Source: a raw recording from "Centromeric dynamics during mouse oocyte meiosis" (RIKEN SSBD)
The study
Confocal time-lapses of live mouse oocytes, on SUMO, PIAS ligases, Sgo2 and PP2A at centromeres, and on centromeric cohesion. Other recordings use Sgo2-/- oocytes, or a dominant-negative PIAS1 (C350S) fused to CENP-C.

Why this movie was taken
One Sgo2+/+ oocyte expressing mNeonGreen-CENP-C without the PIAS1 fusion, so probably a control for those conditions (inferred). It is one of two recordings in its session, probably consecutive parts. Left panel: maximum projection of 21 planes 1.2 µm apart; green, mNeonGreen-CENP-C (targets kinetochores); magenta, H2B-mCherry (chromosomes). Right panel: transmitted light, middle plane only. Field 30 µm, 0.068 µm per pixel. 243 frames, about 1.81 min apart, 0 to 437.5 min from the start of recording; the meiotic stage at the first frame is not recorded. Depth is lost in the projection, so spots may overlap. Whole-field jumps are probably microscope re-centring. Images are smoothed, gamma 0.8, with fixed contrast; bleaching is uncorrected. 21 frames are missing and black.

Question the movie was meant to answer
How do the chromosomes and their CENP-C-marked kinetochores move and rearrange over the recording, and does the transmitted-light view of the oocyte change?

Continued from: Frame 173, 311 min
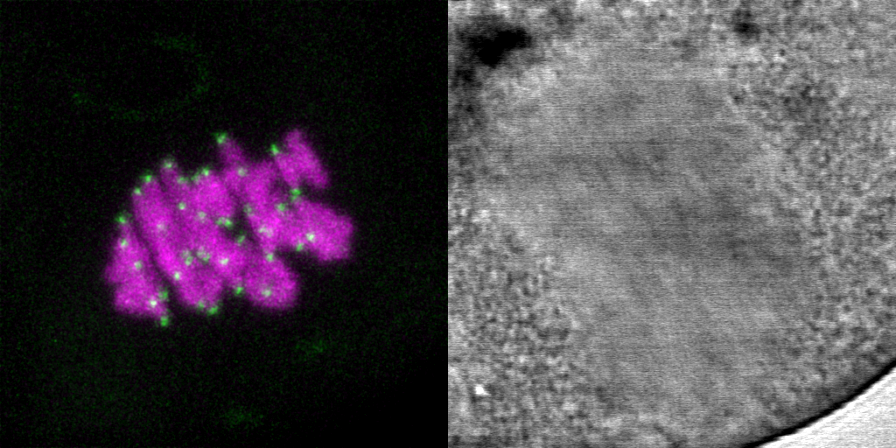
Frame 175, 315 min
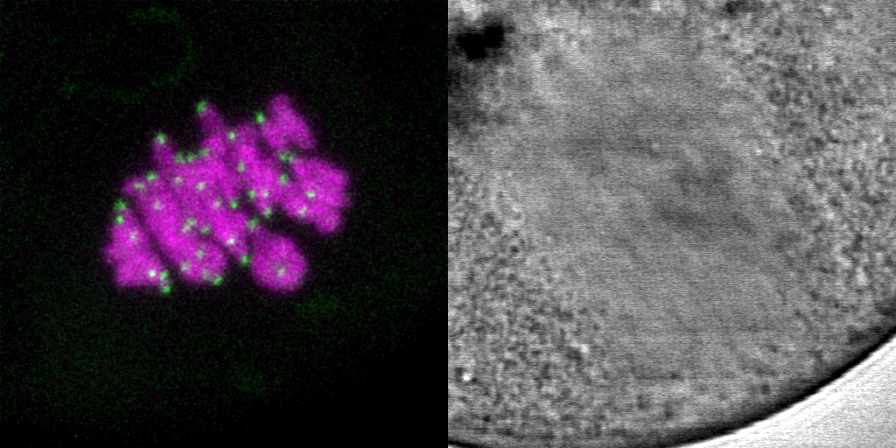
The oocyte keeps its metaphase I-like array while single bivalents are pulled unequally along the spindle axis. The chromosomes and the CENP-C signals beyond both flanks turn by roughly 5-7° in the same direction, so rotation of the spindle, alone or with the oocyte, explains part of the rearrangement.

Beyond this turn, the long bivalent's kinetochores that were retreating at 311 min draw in by another 1 µm or more, leaving the neighbouring CENP-C-capped finger exposed. On the flank nearer the oocyte surface, a round body moves out by about 1 µm and is nearly separate. Its single visible CENP-C site lies over the chromatin, so it may be a bivalent seen end-on with its partner kinetochore hidden; tilt could also expose it. A body standing out at the same place at 259-262 min returned within minutes.

At the plate's end opposite the forked bivalent, a kinetochore pair on each flank closes from about 1.7 to 0.9 µm after 313 min, perhaps as neighbouring bivalents align. The forked bivalent still spans about 3 µm. One body moving out, with kinetochores remaining on both flanks, is not anaphase.

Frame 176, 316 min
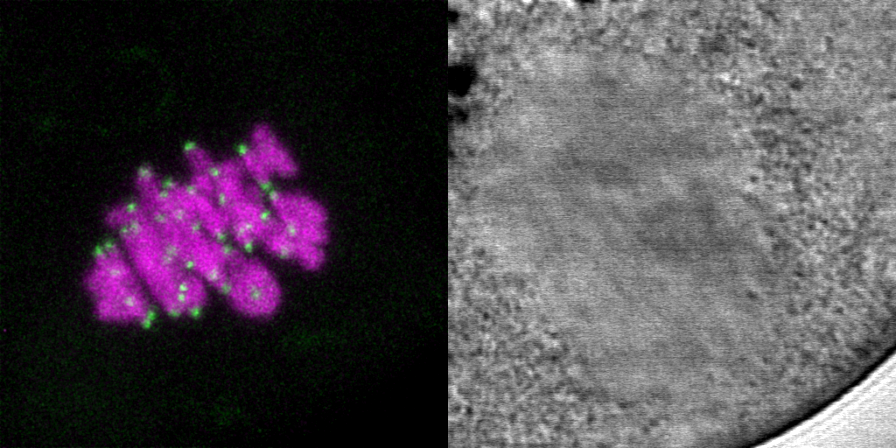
The oocyte keeps its metaphase I-like array, and the bivalent that had moved out shifts partly back. The chromosomes, faint cytoplasmic CENP-C patches and oocyte edge share a shift of about 2.5 µm, so most displacement is drift or re-centring. Beyond it, the round body nearer the oocyte surface moves back by roughly 0.7-1 µm and again abuts its neighbours. Its CENP-C site moves with it, so a changing balance of microtubule pulls is likely, though tilt could contribute. One step cannot show whether the return will last.

The forked bivalent still spans about 3 µm between its kinetochore sites, consistent with linked homologues under tension. At the opposite end, the pairs that closed by 315 min stay close, so that change outlasts one frame. Nearby, kinetochores on the surface-facing flank regroup by about half a micrometre, but their partners cannot be traced. Both flanks keep kinetochores and the fingers still project, without anaphase.

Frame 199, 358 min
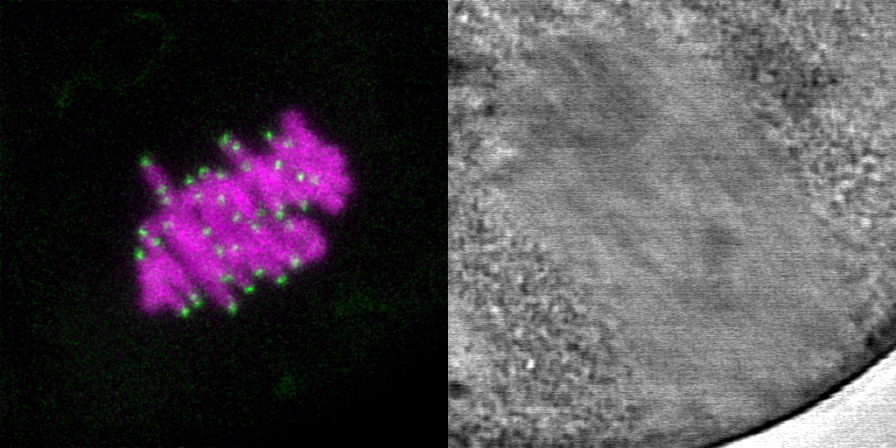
The oocyte regains a tighter metaphase I-like plate as straggling bivalents come into line, with no anaphase. The round body on the surface-facing flank stands clear at 324-331 min. From 336 to 343 min it lengthens against its neighbours and its CENP-C site shifts from the middle toward the surface-facing edge. By 358 min it has merged into that flank, where kinetochores form a fairly straight row. A bivalent seen end-on has probably turned onto the spindle axis under opposing pulls, although tilt could mimic this.

Other clefts narrow and the forked bivalent blends into its neighbours. Meanwhile the CENP-C signals beyond the two flanks move apart again in projection, from about 22 to 24-25 µm, and turn with the plate by about 10°. If they mark the poles, the spindle is tipping back toward the image plane, so part of this tightening is probably a change of view.

Alignment is still not static. At the opposite end, a blunt chromosome sharpens by 351 min into a kinetochore-tipped finger nearly 3 µm long by 358 min, probably pulled poleward. Spindle striations become clearer across the plate, and kinetochores remain on both flanks and centrally.

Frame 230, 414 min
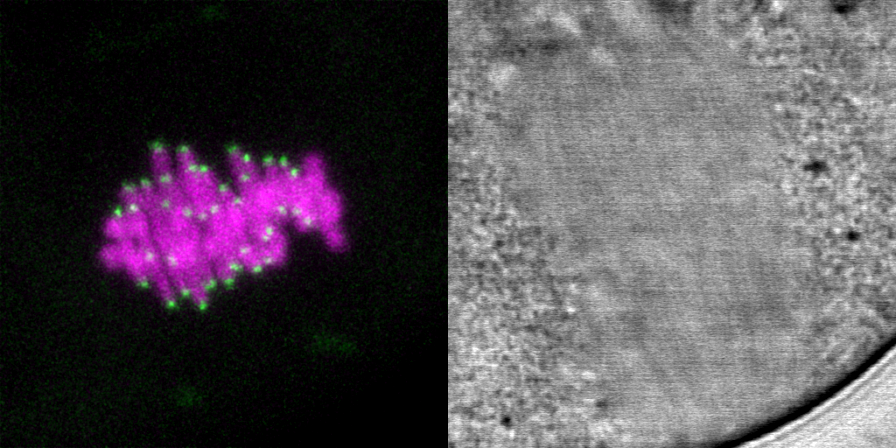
The oocyte keeps its metaphase I-like plate for another 56 min, still holding homologues together while single bivalents are pulled poleward in turn. The round body on the surface-facing flank stands out again at 362 min, so its merging at 358 min did not hold. The nearly 3 µm finger seen at 358 min no longer stands out by 367 min. Around 385-387 min the plate is at its tightest, about 8 µm across the bulk of its chromatin, with an orderly kinetochore row on the flank away from the oocyte surface.

This order loosens again. On the surface-facing flank, a finger about 2 µm long beside the cleft at 394-400 min is gone by 405 min. On the opposite flank, a kinetochore-tipped finger with a side lobe stands out by 400 min and still reaches about 3 µm at 405 min. By 414 min it projects less, as two neighbouring bivalents extend along the same flank. Such staggered excursions toward both presumed poles fit continually changing microtubule forces, though individual chromosomes cannot be traced across every gap.

Beside the deepening cleft, the end cap has two kinetochore clusters about 3 µm apart, its arms pointing outward, consistent with bivalents under tension at the spindle's edge. The plate turns by roughly 15-20°, and the line joining the CENP-C signals on opposite sides turns about 10-15° the same way, so the spindle has probably rotated, alone or with the oocyte. The two patches on the surface side also spread apart, from about 6 to 11 µm. Kinetochores remain on both flanks and centrally, without anaphase.

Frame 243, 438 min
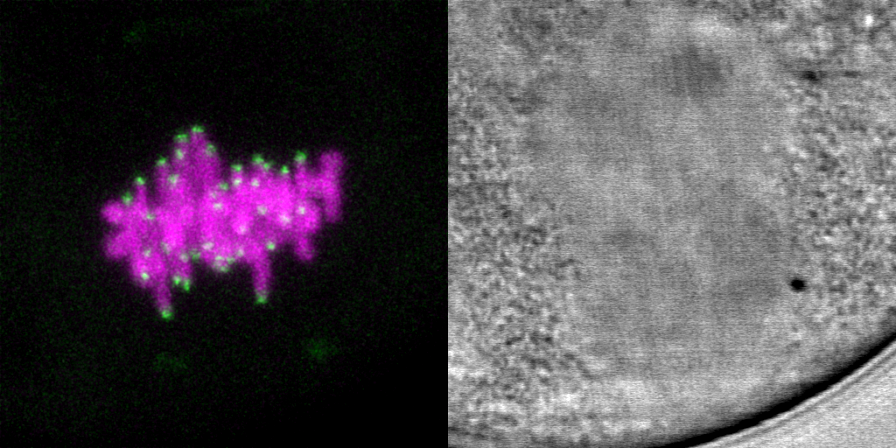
The oocyte ends this recording still in a metaphase I-like state, with homologues linked and single bivalents pulled toward opposite presumed poles. On the surface-facing flank, a kinetochore-tipped bivalent emerges beside the end-cap cleft by 418-421 min and lengthens to about 2.5-3 µm by 438 min. A second finger persists toward the plate's other end on that flank.

On the opposite flank, the pair of bivalents extended at 414 min is nearly level with its neighbours by 430 min. One then projects by over 1 µm between 430 and 434 min, and kinetochores beside it form a stepped peak by 438 min. The cleft nearby fills in as a kinetochore row briefly straightens. Movements toward both poles at different times fit continuing unequal microtubule pulls, not a shared poleward departure.

Bivalents and the two CENP-C patches on the surface side turn roughly 10-15° the same way, whereas the line joining the signals on opposite sides of the plate hardly turns. A tilt or a rearrangement within the spindle is therefore as likely as rotation of the whole oocyte. The organelle-free zone persists, and kinetochores remain on both flanks and centrally. Anaphase, and thus the cohesin protection Sgo2 provides then, was not captured here.

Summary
In meiosis I, homologous chromosomes stay linked as bivalents while microtubules pull their kinetochores toward opposite spindle poles. At 0 min, condensed bivalents lie scattered and not aligned in a plate, with a few apart from the main mass and no nuclear boundary, so this oocyte is probably in prometaphase I. By 47 min, rim bivalents hold their CENP-C pairs 2-3 µm apart along a shared axis, suggesting tension. Alignment is not steady: a band at about 94 min loosens by 110 min, and single bivalents make kinetochore-led excursions, such as the cross-shaped one at 141-154 min.

Between 154 and 172 min, the bivalents draw into a metaphase I-like plate, with many kinetochores on both flanks. Faint CENP-C signals beyond the two flanks move apart from about 20 µm at 105 min to 26 µm by 170-186 min, so the spindle probably elongates as the plate forms. The plate appears looser and oblique around 284-333 min, largely because of tilt, and is tightest at about 385 min. Individual bivalents leave the plate and return, including a round one clear of it at 259-262 and again at 324-333 min, and still project toward either pole at 438 min. Homologues never visibly separate. Anaphase I, when Sgo2 and PP2A are known to protect centromeric cohesin [PMC5612927], falls outside this recording.

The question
The movie answers partly. The chromosomes clearly go from a scattered group (0, 47 and 114 min) to a plate by about 172-210 min, still present at 438 min. Kinetochores move from scattered positions toward opposite flanks, although some appear central throughout, and single ones keep making excursions of 1-4 µm. Individual pairs cannot be followed throughout, because of projection overlap, rotation and missing frames. Sister separation cannot be judged reliably. The other, three-frame recording of this oocyte shows the same scattered arrangement as at 0 min, so it probably precedes this one and does not show what followed.

Transmitted light does change: the organelle-free zone persists and lengthens along the spindle axis, striations are faint by about 148 min and clearest from 181 min, and the oocyte surface comes into view (corner from about 81 min, clear arc from about 210 min). A dark, out-of-focus body also crosses the spindle region between about 81 and 316 min; it lies outside the chromosome plane and has no clear meaning here. No polar body is visible in this field.

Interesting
1. The plate comes to lie nearer the visible oocyte surface: about 21 µm away at 110 min, 17 at 235, and 15-16 from about 284 min to the end. Stage re-centring cannot change this distance, so the spindle may have migrated toward the cortex and then stopped. Moderate confidence; rolling could alter the section, and only a corner of the surface is visible early. Test with whole-oocyte stacks, a membrane marker and actin inhibition.

2. Faint CENP-C signals lie beyond both plate flanks, two patches on the surface side and an arc on the other. Their separation rises from about 20 to 26 µm during plate formation, falls to about 22.5 µm while the plate looks oblique, and returns to 25 µm by 365 min. This fits pole material on a lengthening, then tipping, spindle, perhaps acentriolar organising centres [PMC4501430]. If so, their turning with the plate means spindle rotation, and they are not independent cytoplasmic references. Moderate confidence that they sit at the spindle ends, low for their identity, since autofluorescence or aggregates are possible. Test with pericentrin and tubulin labels, and an uninjected control.

3. Bivalents keep leaving the plate for over four hours without anaphase. Another Sgo2+/+ oocyte from the same session, with the same markers and imaging interval, separates its chromosomes at about 222-231 min, with one set moved away by 233 min, so imaging or CENP-C expression alone is an unlikely cause. Attachments may still be corrected: bivalents often need one or more rounds of correction [PMC3898714], and a single bivalent can keep the checkpoint active in half-volume oocytes [PMC3220673]. The excursions and the delay relative to that oocyte are fairly certain, their cause is not, and starting stages may differ. Test with three-dimensional tracking, Mad2 and cyclin B1 reporters, and more unimaged controls.

